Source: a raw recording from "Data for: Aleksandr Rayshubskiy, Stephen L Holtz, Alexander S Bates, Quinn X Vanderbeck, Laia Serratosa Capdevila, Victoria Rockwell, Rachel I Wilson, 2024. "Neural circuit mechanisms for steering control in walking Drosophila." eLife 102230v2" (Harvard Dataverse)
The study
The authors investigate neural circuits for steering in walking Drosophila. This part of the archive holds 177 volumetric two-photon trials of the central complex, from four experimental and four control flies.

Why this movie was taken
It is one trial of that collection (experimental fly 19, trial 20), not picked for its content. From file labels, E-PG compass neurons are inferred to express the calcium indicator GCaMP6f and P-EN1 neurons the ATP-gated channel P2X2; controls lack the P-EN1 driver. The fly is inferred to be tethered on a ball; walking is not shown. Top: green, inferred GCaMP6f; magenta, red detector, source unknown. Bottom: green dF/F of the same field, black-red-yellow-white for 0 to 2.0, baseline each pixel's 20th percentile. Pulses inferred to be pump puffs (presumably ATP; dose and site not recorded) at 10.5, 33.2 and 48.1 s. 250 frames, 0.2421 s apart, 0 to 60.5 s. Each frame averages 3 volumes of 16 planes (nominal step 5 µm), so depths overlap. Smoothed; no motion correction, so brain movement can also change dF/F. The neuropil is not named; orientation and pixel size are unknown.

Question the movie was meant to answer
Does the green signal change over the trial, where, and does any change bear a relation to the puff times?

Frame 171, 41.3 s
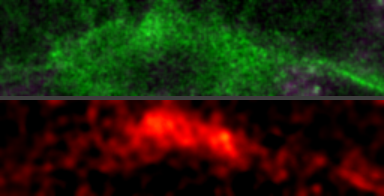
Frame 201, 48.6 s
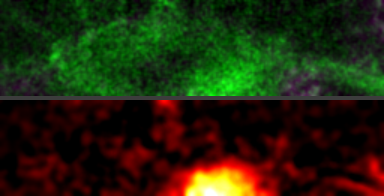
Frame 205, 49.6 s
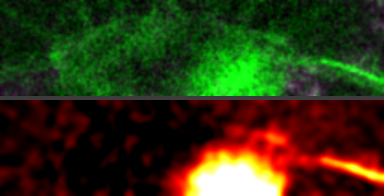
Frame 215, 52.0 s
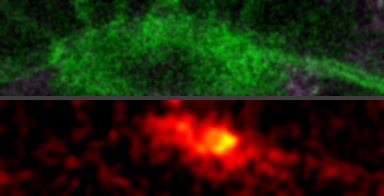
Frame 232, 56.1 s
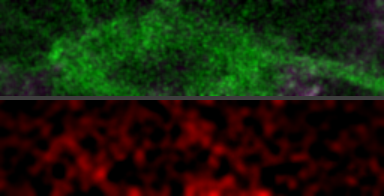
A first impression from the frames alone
After the third puff a second E-PG focus ignites while the old crest focus is still lit, with the arm between them quiet. Seen: at 48.4 s a broad crest band and a separate weak patch at the lower edge are both active. At 48.6 s the lower patch is near the top of the dF/F scale and the crest is almost silent. Inference: a new site was driven and then won by inhibition, so the bump jumped rather than slid. P-EN1 input normally pushes a bump to neighbouring cells, so strong local drive through P2X2 may have exceeded the regime of continuous movement. GCaMP decay and averaging of three volumes could blend a very fast slide into two sites.

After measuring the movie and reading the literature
One puff: compass bump jumps rather than slides
After one puff meant to excite turn-signalling cells, activity in a fly's brain compass rose at a distant spot while the old spot was fading, with little signal between them, but only 1 of 15 puffs met that strict test.

The decisive test, one peak or two in single unaveraged volumes, could not be run. The repeat test came out against a general claim: 1 of 15 experimental puffs, this one, passes a strict two-site test, against 6 of 77 overlapping non-puff windows. What follows concerns one event.

E-PG neurons carry one bump of activity round the ellipsoid body, marking heading; P-EN1 neurons normally push it to neighbouring cells. Here the crest falls from 0.51 to 0.34 dF/F in the first frame after puff 3 while the lower-right site rises from 0.04 to 0.43. The arm at 8-38 degrees stays at 0.06-0.12. A frame later the new site is at 1.74 and the crest at 0.09. The green panel shows the same sequence and the red channel is stable. Old-plus-new profiles fit better than one free bump (chi2 18 against 52), and the result survives seven changes of ring geometry.

Could processing have made this? Each frame averages three volumes, depths are projected together, and the ring bottom is cut off. A sweep of 0.1 s or less would be blurred away; a strong 0.2 s sweep on the bundle side is disfavoured, a weak one only if indicator decay is fast. Indicator decay alone can keep the crest visible: a simulated instant jump predicts 0.57, 0.32, 0.07 there, close to the measured values. So replacement is seen; joint activity and inhibition are not.

Against the wider reading, six of seven fly 17 puffs fit one bump as well or better, some centred in the unseen ring; puff 1 of this movie also fits one bump; fly 23 gives none of five. Upper-arc two-site frames number 1/45 after puffs and 8/955 away. The landing site does repeat: seven of seven examined fly 17 puffs end at 329-351 degrees. The single control movie shows no consistent puff response.

The source paper already reports that PEN1 stimulation makes the bump jump, rarely in controls, usually to the same place. The nearest opened description of the transition, PMC9286743, has the new site appearing before the old one disappears for shifts beyond about 90 degrees, and says this matches experiments with direct stimulation. Left over is one example under P-EN1 drive, unresolved at this frame rate. Most likely a jump (about 75%), of a kind already known.

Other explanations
1. Fast slide blurred by the three-volume average and indicator lag, about 17%. For: sweeps of 0.1 s or less at old-bump amplitude are not excluded (bundle-side coefficient 0.28 +/- 0.45, where 0 is jump and 1 slide), nor firmly a 0.2 s sweep if decay is 0.3 s (0.26 +/- 0.44). Against: with 0.15 s decay it is 0.17 +/- 0.27, with a strong 0.2 s sweep 0.06 +/- 0.09; opposite-arm coefficients are zero or negative. A slide through the unseen ring must still leave the crest by a visible arm.

2. Coincident spontaneous hop, about 7%. For: large hops occur without puffs and 6 of 77 non-puff windows pass the strict test. Against: rise starts within 0.32 s of the puff and reaches the puff-2 site.

3. Brain movement, about 1%. Red is stable to 0.2 px here, and the focus then moves on round the ring.

4. Projection: depths overlap, so two sites in the image need not be separated along the ring exactly as measured. It does not explain the exchange of brightness.

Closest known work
PMC9286743 (opened in passages), nearest: ring-attractor model reproducing Kim et al. 2017. For large shifts the bump 'first emerges in the new location and subsequently disappears at the initial location'; short shifts are smooth; change near 90 deg, said to match experiments. Same: order of events, and large distance (about 116 deg here). Different: direct drive of heading cells for 2 s, not a P-EN1 puff.

PMC12279373 (opened in passages): same flies and method, bump jumps reported; transition not analysed in what I read.

PMC5440168 (opened in passages): P-EN cells excite and shift E-PG activity; no two-site jump in the passages.

PMC10881397 (opened in passages): ATP/P2X2 in PFL2 cells; method only.

PMC10881393 (opened in passages): cue jumps; no P-EN1 puff found.

Kim et al. 2017 and Green et al. 2019 were not opened; known only through the above. Left as new: at most one example of this transition with P-EN1 drive.

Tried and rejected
- Generalising from repeated mixing weights: rejected after the one-bump comparison. Only 1 of 15 puffs passes, and in a check five of the seven fly 17 transition frames had a residual over z 3.
- Distance rule: at more than 100 deg, 1 of 5 fly 17 and 19 puffs passes the strict test (0 of 5 fly 23); at 54-84 deg 0 of 5. Too few to test.
- Arm averages in a forward simulation could not separate a jump from a slide of 0.2 s or less; the sweep fit does so only for slow or strong sweeps.
- fly19_trial11 as same-fly no-puff control: no anatomy.
- Single-volume test of jump against slide: raw volumes not available, so not run.
- Strict test limits: one frame per puff may miss the transition; windows overlap; most other flies' ring bottoms are also cut.

